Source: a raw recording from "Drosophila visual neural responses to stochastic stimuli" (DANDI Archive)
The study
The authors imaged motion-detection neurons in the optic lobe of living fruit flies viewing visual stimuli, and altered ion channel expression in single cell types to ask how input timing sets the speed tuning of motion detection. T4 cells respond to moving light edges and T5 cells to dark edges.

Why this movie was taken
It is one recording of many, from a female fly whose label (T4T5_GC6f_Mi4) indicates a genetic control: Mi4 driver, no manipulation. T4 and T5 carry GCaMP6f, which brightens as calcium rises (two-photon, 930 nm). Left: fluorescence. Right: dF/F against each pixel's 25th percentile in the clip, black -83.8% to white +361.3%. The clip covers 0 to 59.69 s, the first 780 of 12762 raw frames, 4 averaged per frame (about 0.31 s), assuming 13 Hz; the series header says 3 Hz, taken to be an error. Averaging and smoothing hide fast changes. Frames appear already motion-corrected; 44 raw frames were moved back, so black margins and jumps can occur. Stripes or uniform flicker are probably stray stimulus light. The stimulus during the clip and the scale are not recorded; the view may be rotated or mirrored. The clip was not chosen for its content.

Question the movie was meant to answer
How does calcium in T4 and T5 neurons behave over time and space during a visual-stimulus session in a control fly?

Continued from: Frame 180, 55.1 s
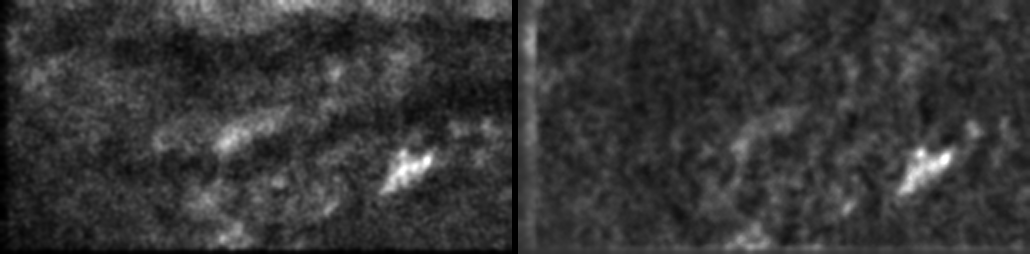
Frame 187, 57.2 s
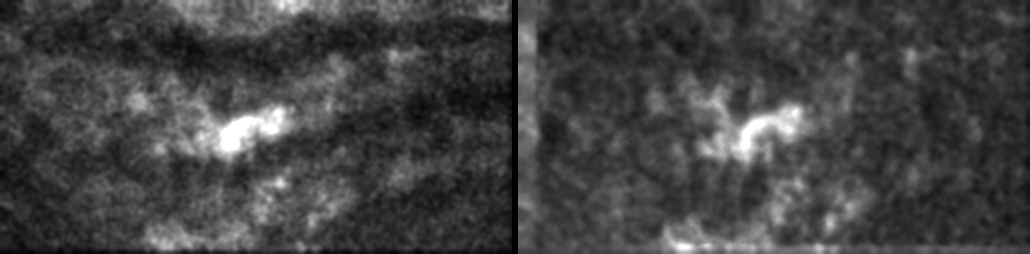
T4/T5 activity moves from the lower-band cluster to several sites farther from the arbor's end, finishing in a strong middle-band response. The cluster dims from 55.4 s and is near baseline by 56.6 s, again about a second to clear. As it fades, three small boutons farther along the lower band switch on by 55.7 s, joined at 56.0 s by a compact spot and a clear rise in the middle band. Most of these have weakened or gone by 56.6 s, when an outer lower-band spot, on since 56.3 s, is intensely active.

The middle-band site then rises again, and by 57.2 s a curved process linking swellings is intensely active, with weaker branches beside it. It matches the curved neurite that was active twice at 30.5-32.9 s, so the same site again gives a paired response about 25 s later. This is probably one branching terminal driven twice, although overlapping axons or a focus shift at 56.6 s could produce the dip. Lower-band terminals rise alongside it, so near-coincident drive across both bands recurs. Its return after about the same interval as the stray-light cycle favours a repeating, patterned or reversing stimulus over a single sweep, but coordinated spontaneous activity remains possible.

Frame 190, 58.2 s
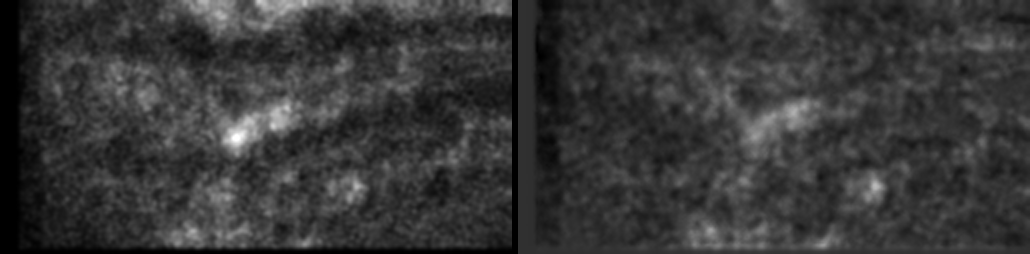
The strongly driven middle-band T4/T5 terminal is clearing its calcium while a few other sites respond weakly. Its side branches are already fading by 57.5 s, when the curved core is still high, so they were probably less strongly driven or belong to other axons. The core loses about half its signal between 57.5 and 57.8 s and remains moderately raised now, near 100% above baseline. One swelling is especially bright in fluorescence but no higher than its neighbours in dF/F, which suggests dense label there. Tissue displacement and blur at 57.8 s probably exaggerate the drop, though the decline began earlier.

The lower-band terminals that rose with it also fade by 57.5 s, but one compact group is raised again at 57.8 s and is sharper now. It may be a site active at 57.2 s driven a second time, although a focus shift could contribute. A thin neurite, probably an axon, becomes faintly active along the gap bordering the middle band at 57.5 s, before the large displacement, and persists. These separate schedules fit local drive, with spontaneous activity still possible.

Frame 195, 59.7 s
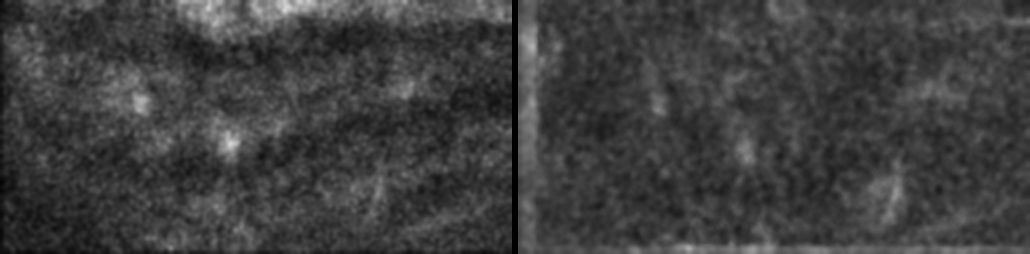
The T4/T5 population ends the clip mostly near baseline, with a few weak local responses. The curved middle-band terminal loses most of its remaining elevation by 58.8 s. One swelling on it does not follow: it falls to about 40% above baseline at 58.5 s and returns to about 100% at 59.4 s. Dense label makes it look bright in fluorescence, but this rebound is probably a small renewed response, or tissue shifting slightly in focus.

The compact lower-band group also outlasts the rest: it broadens at 58.5 s, weakens, and is still raised at 59.1 s. By 59.7 s the signal at this site has become a thin oblique process beside a diffuse patch. Staying raised for about 2 s outlasts the roughly one-second clearance seen elsewhere, so it probably received further drive, or overlapping axons took turns; a focus shift could also change the shape.

A small middle-band bouton and a diffuse patch toward the arbor's end rise weakly by 59.7 s. Diffuse stray light has been climbing again since about 57 s, so a brightening display may be starting to drive these cells; spontaneous activity would also fit such sparse responses. The bright dF/F rim reflects baselines lowered by missing data, not calcium.

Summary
T4 and T5 neurons compute local motion direction in their dendrites and send axons to the lobula plate, where four layers group preferred directions in other work (PMC7069908). The bands here are probably such layers, though T4 and T5 share one indicator.

Most terminals stayed near resting calcium, while small groups responded briefly and in turn. One arbor built up from 9.8 s and quieted unevenly from 11.7 s. Bouton clusters then lit up in sequence within the middle band, toward the arbor's end at 12.6-13.5 and 23.4-25.5 s, and away from it at 35.4-37.5 and 47.1-49.2 s, with a weaker return by 51.4 s. Scattered groups were active at 29.5-34 s, and strong responses moved between lower and middle bands at 53.5-57.2 s. Quiet spells (17.2, 28.6, 44.0, 52.6 s) separated the bouts. Rises often took a frame or two; clearance often took about a second.

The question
The movie answers it partly. In this control fly, T4/T5 calcium is sparse, local and transient: at 12.9 s a few bouton clusters and a thin process are active while most tissue is at baseline. The stimulus is not recorded, but probable stray display light gives a clue. It rises at 8-13 and 32-38 s, falls at 21.5-26 and 46.5-51 s, and follows nearly the same roughly 25 s cycle in four other flies of the dataset, three of them controls. The four middle-band relays fall within these changes or as they level off, so they are probably evoked: perhaps light edges, which would favour T4, then dark edges, which would favour T5, moving one way and then back. Another T4/T5 study began its recordings with such edges (PMC13211874). The responses at 29.5-34 and 53.5-57.2 s began under dim, steady light and could be evoked or spontaneous. Direction and speed tuning still cannot be measured. Averaging, realignment and focus shifts limit timing, and one control fly says nothing about Mi4's role.

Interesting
First, the same middle-band terminals light up in one order at 12.6-13.5 and 23.4-25.5 s and in the opposite order at 35.4-37.5 and 47.1-49.2 s. Two other control flies also reverse their order between the two cycles. This could map edges crossing neighbouring receptive fields both ways. I am fairly sure of the reversal, less of the cause. Because terminals respond both times, either axons with opposite preferences overlap here or single terminals are incompletely direction-selective. Aligning unaveraged frames with the stimulus log, plus edges in each direction, would test it.

Second, separate bands respond almost together (12.9, 53.8, 57.2 s). If they are layers with different preferred directions, shared drive may include flicker or mixed motion. The overlap is fairly clear; the layer identity is not. Comparing moving edges with flicker would test it.

Third, one middle-band site gave a paired response at 30.5-32.9 s and again at 56.0-57.2 s, and a lower-band site responded at 29.8 and 55.1 s, close to one light cycle apart. This could be a repeated stimulus, but two repeats could be coincidence, so confidence is moderate. More cycles, and a recording in darkness, would distinguish these.

